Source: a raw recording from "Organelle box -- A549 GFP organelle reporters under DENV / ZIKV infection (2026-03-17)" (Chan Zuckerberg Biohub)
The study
Live A549 human lung adenocarcinoma cells, each well carrying one GFP-tagged organelle marker, were imaged in 3D on a spinning-disk confocal with dengue virus, with Zika virus, or uninfected. The collection allows organelles to be compared across these conditions over time.

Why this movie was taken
It is one of nine fields from the Zika well (D2) with this marker; fields of one well may overlap and are not independent replicates. Left: GFP-H2BC21, a histone marking chromatin, as a maximum projection that may not span the cells' whole depth (gamma 0.7, fixed contrast; the brightest parts can saturate). Right: one plane of label-free phase reconstructed from brightfield. Scale 0.353 µm per pixel. Five frames, at 0, 6, 12, 18 and 24 h after the first. Filming began a few hours after virus was added; exact delay and dose are not given. No channel shows which cells are infected. Cells can move, divide or detach unseen between frames. Bleaching, drift and focus are uncorrected. The field was not chosen for what it shows and may be uneventful.

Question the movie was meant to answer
Do nuclear number, shape, chromatin pattern or brightness, and cell appearance in phase, change over 24 h in a Zika-exposed well, and if so, how?

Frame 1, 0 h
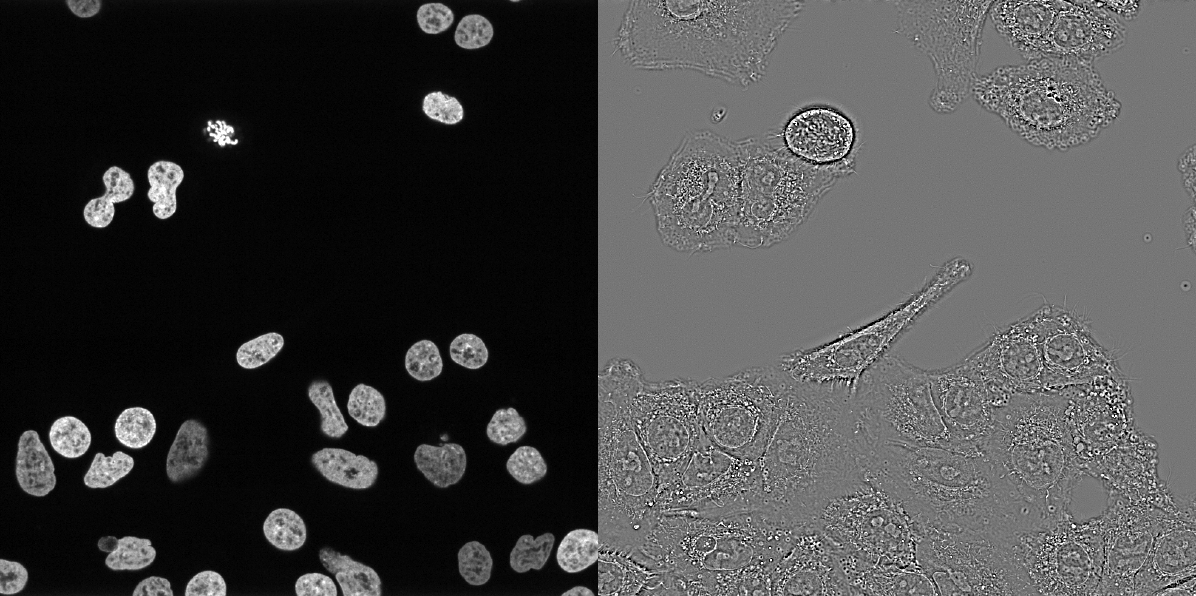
These A549 cells carry H2BC21-GFP, a core histone packaged into nucleosomes, so its signal maps how DNA is folded: brighter where chromatin is compact, dark where nucleoli exclude it. Zika copies its RNA in the cytoplasm on remodelled ER membranes, so any nuclear effect would probably be indirect, through crowding by replication compartments, cytoskeletal rearrangement, stress or death, although in other studies the viral polymerase NS5 also enters the nucleus. The experiment asks whether such effects appear over the next day.

For now the culture looks alive and growing. The cells lie flat in islands with open space between them, and one elongated cell extends a long process from an island edge into the gap, probably migrating. Most nuclei are in interphase, smooth and oval with fine chromatin texture and clear nucleoli. One cell has rounded up, its chromosomes condensed into a bright, irregular cluster, most likely prometaphase; the separate chromosome arms argue against apoptotic clumping.

Several nuclei are already indented or lobed, strikingly so in two neighbouring cells with dumbbell shapes, and a few have small bodies beside them that could be blebs or micronuclei. Cancer lines often show this, so it cannot be assigned to Zika. Brightness differs between nuclei, probably through uneven reporter expression, chromatin density or nuclear depth.

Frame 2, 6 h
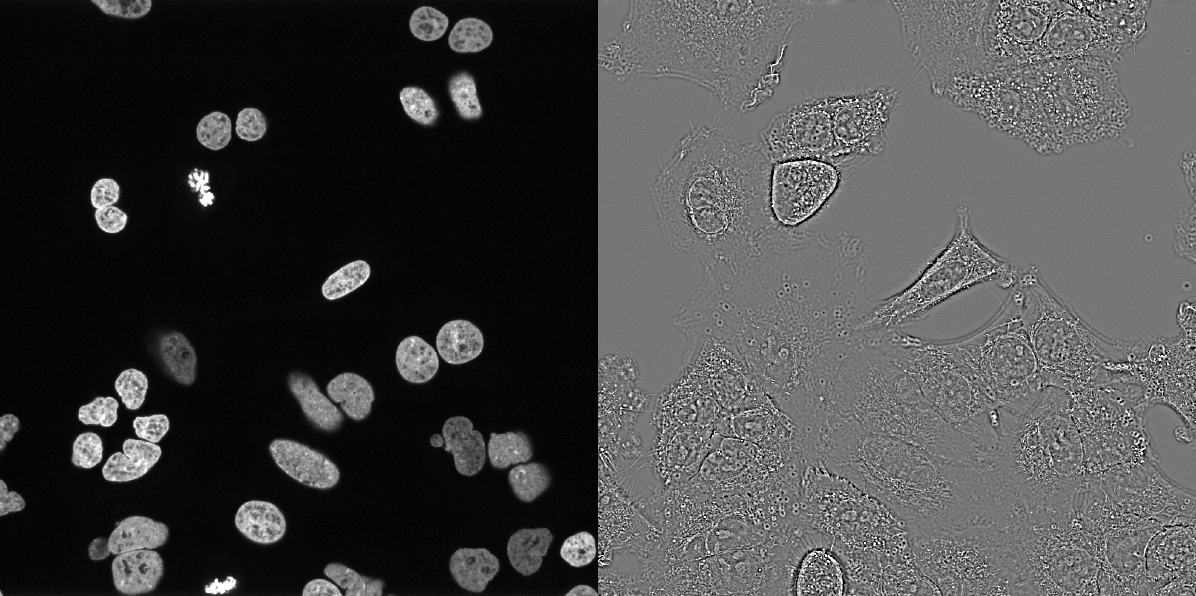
Proliferation dominates these six hours, so any virus present has not stopped the cell cycle across the field. The prometaphase cell appears to have finished dividing: two smaller interphase nuclei lie side by side near its former place. Two large round nuclei in the lower island are replaced by four smaller ones, which suggests two more divisions, and a nucleus in the upper island has probably also given rise to a pair.

Two other cells have now rounded up with condensed chromosomes. One is probably the neighbour whose dumbbell nucleus has disappeared, which would mean that its odd shape did not block mitotic entry. Its chromosomes form two unequal, connected clusters, perhaps incomplete alignment, but one frame cannot show an error. The other dumbbell persists as two tightly apposed lobes.

The elongated cell has migrated roughly 40 µm into the gap, and a flat cell with a dim nucleus has spread out behind it. Several island nuclei look larger, consistent with interphase growth, and smoother, though focus could blur chromatin and nucleoli. I see no clear pyknosis.

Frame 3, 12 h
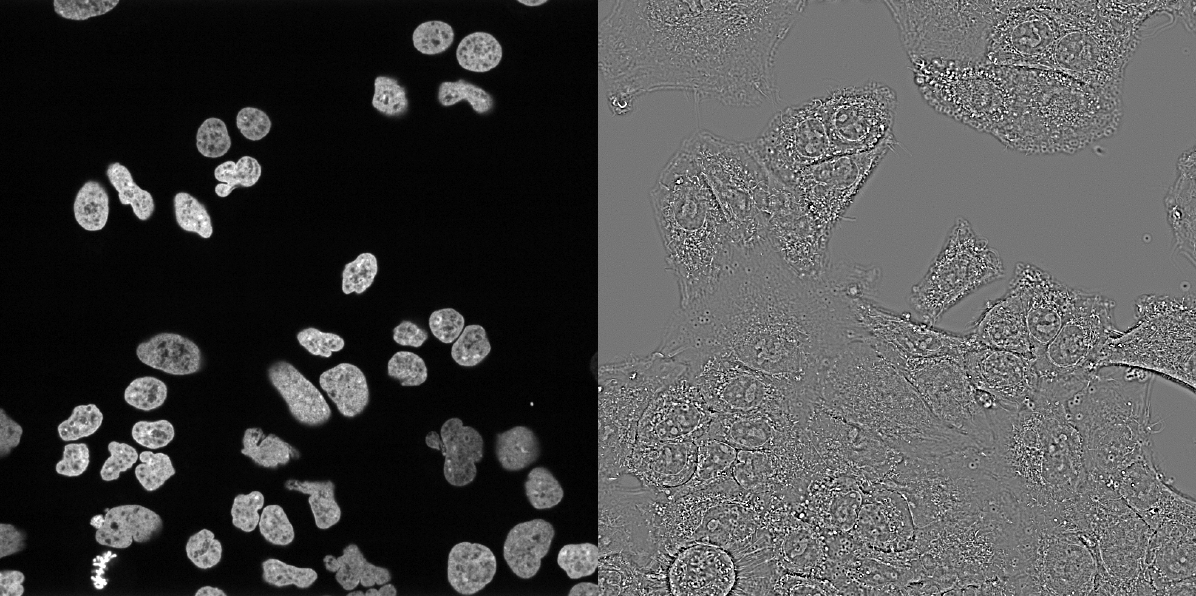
Cells keep cycling, but more nuclei are now misshapen, many apparently after recent mitosis. The two round nuclei at the island's edge have become four smaller ones, suggesting two divisions. The upper mitotic cell has exited: the likely daughters include a nucleus with several lobes and a tapered one, so its earlier scattered chromosomes may have been enclosed unevenly. Beside it, the dumbbell's two lobes give way to an oval and a knobbly nucleus with a cell border between them, so that cell probably divided too.

The migrating cell has lost its long shape; two notched nuclei nearby could be its daughters. Near the bottom, another cell has rounded up with condensed chromosomes, and its neighbour carries a small, bright clump, perhaps a condensed micronucleus.

Flawed segregation or incomplete nuclear reshaping after mitosis could explain these lobes. Zika-driven cytoskeletal remodelling, reported elsewhere, is also possible but unproven here. Fine chromatin texture and nucleoli remain visible, so the earlier smoothing was probably partly focus; I see no widespread death.

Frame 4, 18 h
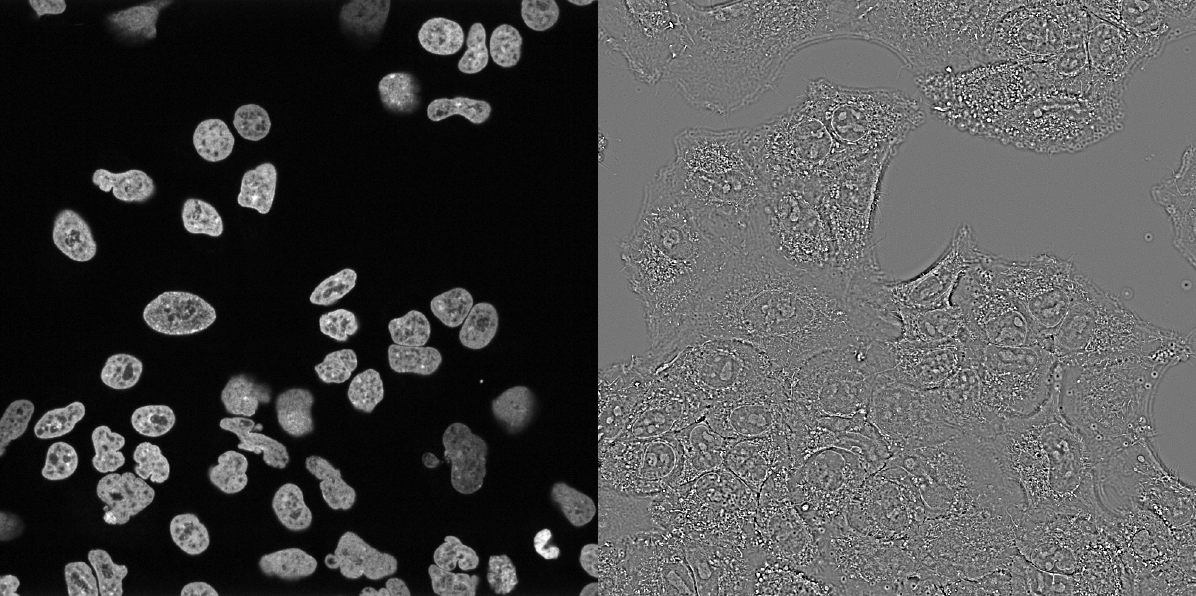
Division continues, and at least one misshapen nucleus appears to remodel. The mitotic cell near the bottom has left mitosis, and two elongated nuclei side by side near its former place are probably its daughters. The large pair in the central island is replaced by four smaller nuclei, each with about half a parent's total histone signal, which suggests two more divisions.

The many-lobed post-mitotic nucleus in the upper island is probably now the smoother, angular one, which favours delayed reshaping over lasting damage there. Elsewhere defects persist: a ragged nucleus has drawn out into a narrow, bent shape, the bright clump still sits against its now furrowed neighbour, and a dim lobed nucleus has a small separate body beside it, perhaps a micronucleus.

At lower right, chromatin in one cell has condensed into a compact, bright crescent although the cell stays spread. The crescent and a coarse-textured nucleus beside it each carry about half the signal of the large nucleus that lay there at 12 h, so they are probably sisters and the crescent is one daughter's chromatin rather than chromosomes awaiting division. It may be slow to unfold after mitosis, or may have recondensed under stress; early pyknosis remains possible. The formerly isolated migrating cell has joined the island, and most cells remain spread, so there is no widespread cytopathic effect.

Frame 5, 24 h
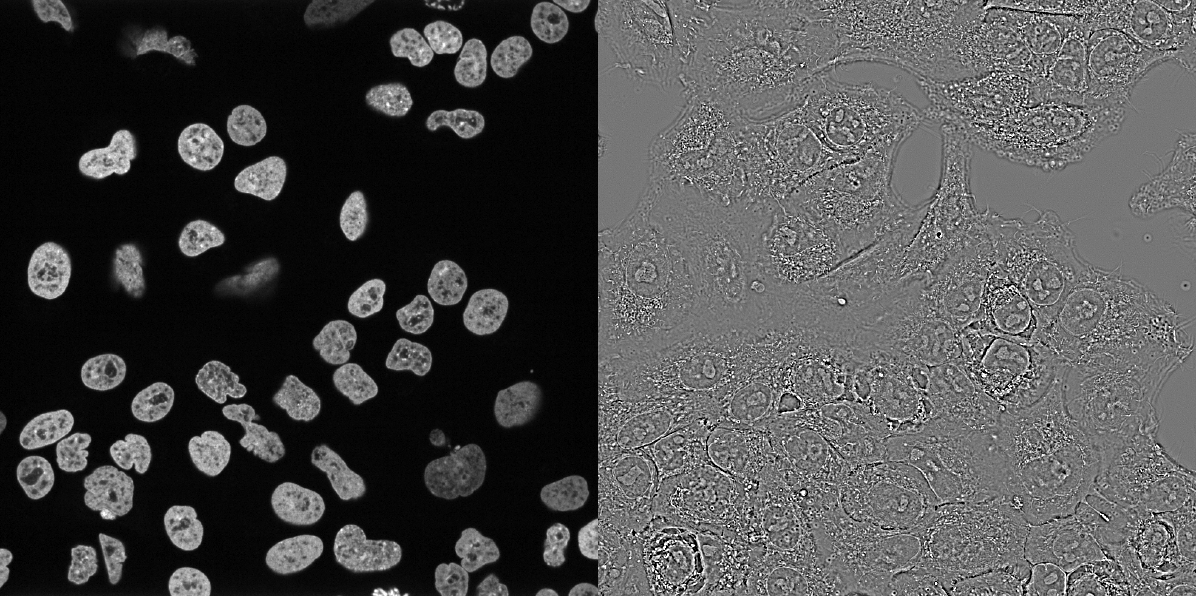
Cells still divide and close the gaps between islands, so 24 h in this Zika-exposed well brings no general arrest or collapse. The large, speckled nucleus of the upper island, perhaps already preparing for mitosis, is replaced by two blurred nuclei about 44 µm apart, probably daughters. Another likely pair lies near the top, and condensed chromosomes at the bottom edge suggest a new mitosis. One cell has stretched from the lower island to the upper, enclosing part of the gap.

The crescent's position now holds a single small, lobed nucleus with decondensed chromatin and about the same total signal. The condensation was therefore probably reversible and led to no division, which fits late unfolding of a daughter nucleus better than pyknosis. The angular nucleus has smoothed further, but the ragged one is now two lobes joined by a narrow neck, and the separate body beside the dim nucleus persists.

The new change is cytoplasmic: six or seven cells have acquired coarse, vesicle-like structures and dark rims around the nucleus, including two neighbours in the right-hand island and the cell that held the crescent. Most of these nuclei are of ordinary size, and only two are clearly small. Swollen ER or other vacuoles from stress or infection could produce this, as Zika remodels ER beside the nucleus in other cells [PMC13517270]; contraction in a crowded sheet is another possibility. Without an infection marker, Zika's role remains open.

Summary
H2BC21-GFP sits in nucleosomes, so it follows chromatin through the cell cycle: fine-textured in interphase, compact in mitosis, then unfolded in the daughters. Zika copies its RNA in the cytoplasm, so nuclear effects would probably come through crowding, cytoskeletal change, stress or death, although NS5 can enter nuclei.

These A549 cells mainly proliferated. A prometaphase cell at 0 h was replaced by a probable daughter pair at 6 h. Its dumbbell-shaped neighbour had probably entered mitosis by then, leaving a lobed and a tapered daughter at 12 h. Further pairs replaced single nuclei in every interval, and mitotic chromosomes appeared at 0, 6, 12 and 24 h. At 18 h one daughter nucleus was a condensed crescent, which had unfolded by 24 h. Lobed nuclei became more common from 12 h; individual nuclei smoothed, but others stayed lobed or notched. Meanwhile the cells spread and migrated, the islands joined, and by 24 h six or seven cells had coarse, vesicle-like structures and dark rims around the nucleus.

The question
The movie partly answers it. Nuclei rose from about 33 at 0 h to about 60 at 24 h, mostly through division, though cells crossing the field edge also affect the count. Clearly indented or lobed nuclei rose from about a fifth at 0–6 h to a third at 12 h and stayed there. Chromatin condensed locally, but its texture changed little across the field; median nuclear brightness fell by about 14%, which bleaching or reporter dilution could explain. In phase, cells filled gaps without widespread rounding or loss, and the perinuclear change at 24 h is the main hint of late stress.

Two uninfected fields of the same experiment also roughly doubled their nuclei and contained lobed nuclei (19–28% at 24 h, against 33–40% in this and two other fields of the Zika well), so shape alone does not mark infection, and one well per condition cannot settle the difference. The uninfected fields showed some thick-edged, contracted cells but no clear perinuclear rings; another Zika field showed one such ring and two blistered cells. In other A549 work, Zika-driven rounding begins near 24 h after infection at high dose [PMC9431523], so these may be early effects, but infected cells are unmarked and Zika's role remains unproven. Multilobed nuclei and micronuclei are reported after Zika in neural progenitors, more than in other cell types tested [PMC9093132].

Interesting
1. Two small chromatin bodies may have different fates. One beside a dim nucleus persists from 6 to 24 h, possibly from 0 h, with no division evident. Another, dim at 0–6 h, is probably the bright clump at 12–24 h, again without division of its neighbour. Micronuclear rupture or collapse could explain this and might recruit cGAS, though in one reporter line this was infrequent in interphase [PMC10837050]. Confidence is moderate for persistence, low for mechanism; test with frequent 3D imaging, lamin B1, cGAS and viral staining.

2. Neighbouring pairs seem to divide within the same interval: two in the lower-left island by 6 h, two at the island edge by 12 h, and two in the central island by 18 h. They may be sisters sharing inherited cycle timing. Confidence is low to moderate; test by lineage tracking with FUCCI against random neighbours.

3. Most cells with perinuclear rings at 24 h form probable sister pairs born in the previous 6–18 h, including the crescent's cell and its likely sister. A stress or infection inherited from the mother cell could make sisters change together, but shared surroundings could too. Confidence is low to moderate; test with ER and viral-antigen staining after lineage tracking, beside uninfected wells.

